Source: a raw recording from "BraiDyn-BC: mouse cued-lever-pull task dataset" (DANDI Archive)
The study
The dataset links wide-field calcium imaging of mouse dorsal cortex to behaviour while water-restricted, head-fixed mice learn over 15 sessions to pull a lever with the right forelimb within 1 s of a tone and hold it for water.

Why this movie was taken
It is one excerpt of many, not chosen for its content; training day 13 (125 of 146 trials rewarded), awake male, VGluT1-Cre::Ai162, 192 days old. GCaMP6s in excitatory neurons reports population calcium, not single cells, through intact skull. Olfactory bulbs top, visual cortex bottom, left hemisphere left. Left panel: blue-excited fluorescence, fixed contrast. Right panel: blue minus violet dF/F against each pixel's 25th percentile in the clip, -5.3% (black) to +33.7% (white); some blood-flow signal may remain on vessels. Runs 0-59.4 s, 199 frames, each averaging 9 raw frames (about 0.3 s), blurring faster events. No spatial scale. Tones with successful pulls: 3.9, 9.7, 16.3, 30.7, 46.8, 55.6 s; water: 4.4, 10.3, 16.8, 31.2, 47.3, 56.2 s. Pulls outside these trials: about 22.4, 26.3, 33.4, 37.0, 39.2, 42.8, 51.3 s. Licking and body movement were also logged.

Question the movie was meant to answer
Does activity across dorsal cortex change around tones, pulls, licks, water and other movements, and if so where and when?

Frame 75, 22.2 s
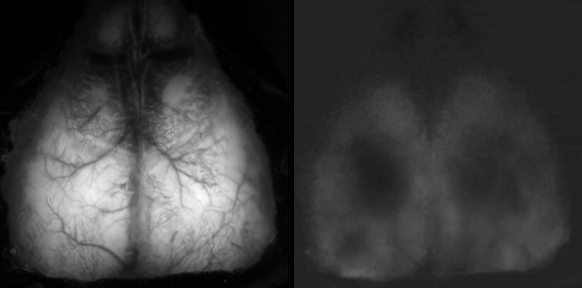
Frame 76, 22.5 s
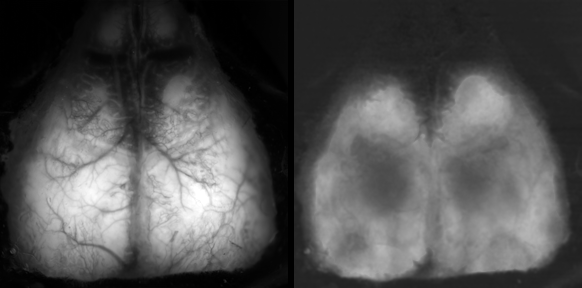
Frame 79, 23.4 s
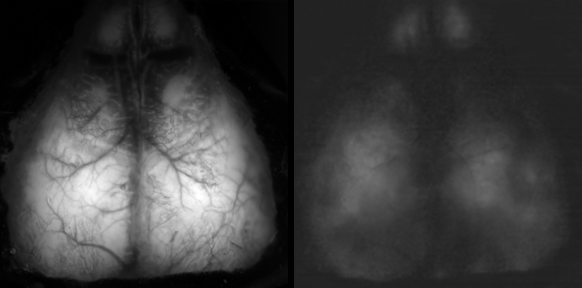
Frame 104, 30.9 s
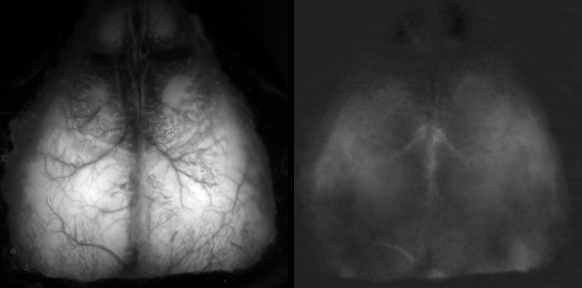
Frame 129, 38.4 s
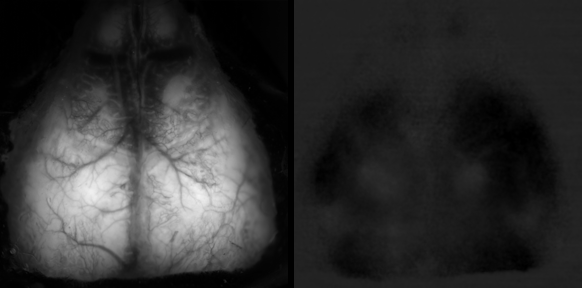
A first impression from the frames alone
Stereotyped cortex-wide bursts around very brief uncued pulls: the discharge may cause the lever twitch, not the reverse. Seen: at 22.5, 39.3 and 42.9 s nearly the whole cortex ignites within a frame or two, in a similar layout, and collapses within about a second. Visual cortex reaches the display ceiling in the last two. Logged: the accompanying pulls are very brief, with at most one tongue contact, whereas rewarded pulls are held. Known: interictal-like events occur in some GCaMP6 lines (PMC5604087). Inference: an abnormal or strongly synchronised cortical event could jerk the forelimb and be logged as an uncued pull. Arousal-linked voluntary pulls remain possible. This matters because such pulls would contaminate any movement-versus-task comparison.

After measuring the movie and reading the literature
Brief cortex-wide bursts in one lever-pulling mouse
In one of four mice, in three of its training sessions, most of the upper brain surface lit up for about a second or less, in 18 of 25 cases close to the start of a lever pull, but nothing measured shows that these bursts cause the pulls or that they are abnormal.

Two tests the idea needs could not be run: field potential, and lever position against unaveraged frames. The one timing test that could be run does not support the claim that a discharge causes the pull.

What is seen is solid. At 22.5, 39.3 and 42.9 s mean cortical signal jumps to 14.6, 22.5 and 21.2% with half-widths of 0.7-0.8 s, while rewarded pulls rise 6.5-9.1% and stay up. Motion, clipping and violet subtraction do not explain it. Averaging nine frames should lower and broaden a fast event rather than create one, but it hides true width and order, and the clip is one minute of a 30-minute session.

One criterion counts 25 events in three of three clips of this mouse, and 1, 0 and 0 in three other mice; scaling to each clip's own variability leaves 5, 5 and 11 versus none. That is one animal, and the oldest of the four. The events are not strictly stereotyped: map correlation has a median of 0.51.

They cluster at pulls: 18 of 25 begin within 0.45 s of a pull start, against 6.3 expected, though the main clip alone is not significant. Fourteen of those 18 appear to precede the pull, by a median 0.064 s, but simulated events averaged in the same way appear 0.056-0.104 s early, so no lead is detected. Four bursts in the main and day-5 clips had no pull within 0.8 s; each was followed by one 0.8-1.5 s later, which I did not test against chance. Eighteen of 31 brief pulls had no burst, and 5 of 16 long ones did. The suggestion that such pulls are burst-driven twitches is therefore unsupported; a lead below a tenth of a second stays open.

Whether the bursts are abnormal is undecided. Rate, size and bilateral extent resemble the epileptiform events of PMC5604087. Visual-cortex weighting, varied maps and coupling to behaviour do not, and body load fails to separate this mouse from the others. A strong normal movement or arousal transient is slightly more likely, in my judgement; brief twitches are known, and the one qualifying event in another mouse also fell at a brief pull.

The source paper says its animals showed no such aberrant events (Fig. S2a,b, not available). What remains new is one animal with pull-clustered bursts that deserves a check against that statement at full frame rate.

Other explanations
B. Abnormal hypersynchrony of the kind known in GCaMP lines, present from day 1 (about 40%). FOR: 25 events in this mouse's 3 clips versus 1 in 3 other mice; 0.08-0.2 Hz, >10% rise and both hemispheres, against about 0.1-0.5 Hz, >10% and near-always symmetric in PMC5604087. AGAINST: that paper's events are largest antero-laterally, usually weak or absent in visual cortex, with no obvious behaviour, while these often peak in visual cortex and cluster at pulls; maps vary (median r 0.51); one older animal; source paper denies such events. Load was no better evidence: the correlation of load with peak signal is 0.21, 0.51, 0.45 in this mouse and 0.71, 0.79, 0.44 in the others, so it does not separate them, and day-1 burst bins lean to more load (1.0 versus 0.65).
C. Discharge jerks the forelimb (first reader; about 7%). AGAINST: 14 of 18 paired onsets precede the pull, median -0.064 s, but simulation shows the 0.3 s averaging alone gives -0.056 to -0.104 s, so no lead is detected; 42.8 s frame holding the pull shows no rise; 4 of 13 bursts in the two clips without merged bouts or nearly so (main, day 5) have no pull within 0.8 s; 18 of 31 brief pulls in this mouse have no burst and 5 of 16 long ones do; one accompanies a cued rewarded pull (day 1, 4.0 s). FOR: all 4 of those bursts are followed by a pull 0.8-1.5 s later, which was not tested against chance; a lead below about 0.1 s is not excluded.
D. Slow-wave event in drowsiness (about 6%): no pupil or field data.
E. Optical, motion or blood artefact (<2%).

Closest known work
PMC5604087 (passages opened) is nearest. Same: brief, large, near-symmetric widefield events in GCaMP6 mice, found by prominence and width; 1 of 5 Slc17a7-Cre;Camk2a-tTA;Ai93 mice had them. Differs: field-potential confirmation, antero-lateral bias, no obvious behaviour; Ai162 not in the passages found. PMC13326863 (passages opened): spontaneous twitches tied to arousal; auditory cortex, no such bursts in the passages. PMC9671502 (passages opened): slow activity seconds before self-initiated pulls. PMC5550430: abstract only, drug-induced visual-cortex events. PMC6086366 could not be opened. Left as new: only that one VGluT1-Cre::Ai162 mouse in this dataset has bursts, of uncertain kind, clustered at pull starts.

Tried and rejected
Artefact by motion, clipping or violet subtraction: rejected. Cortical lead over the lever: measured, then explained by averaging bias. Bursts specific to brief pulls: 13 of 31 brief versus 5 of 16 long, not specific. My earlier statement that weak load coupling sets this mouse apart: withdrawn, true of one clip only. Coupling in the main clip alone: 3 of 5, p=0.065. Fixed map as a classifier: rejected, maps too variable. Non-burst pull lags scatter too widely between mice (medians -0.42 to 0.17 s) to serve as a timing control.

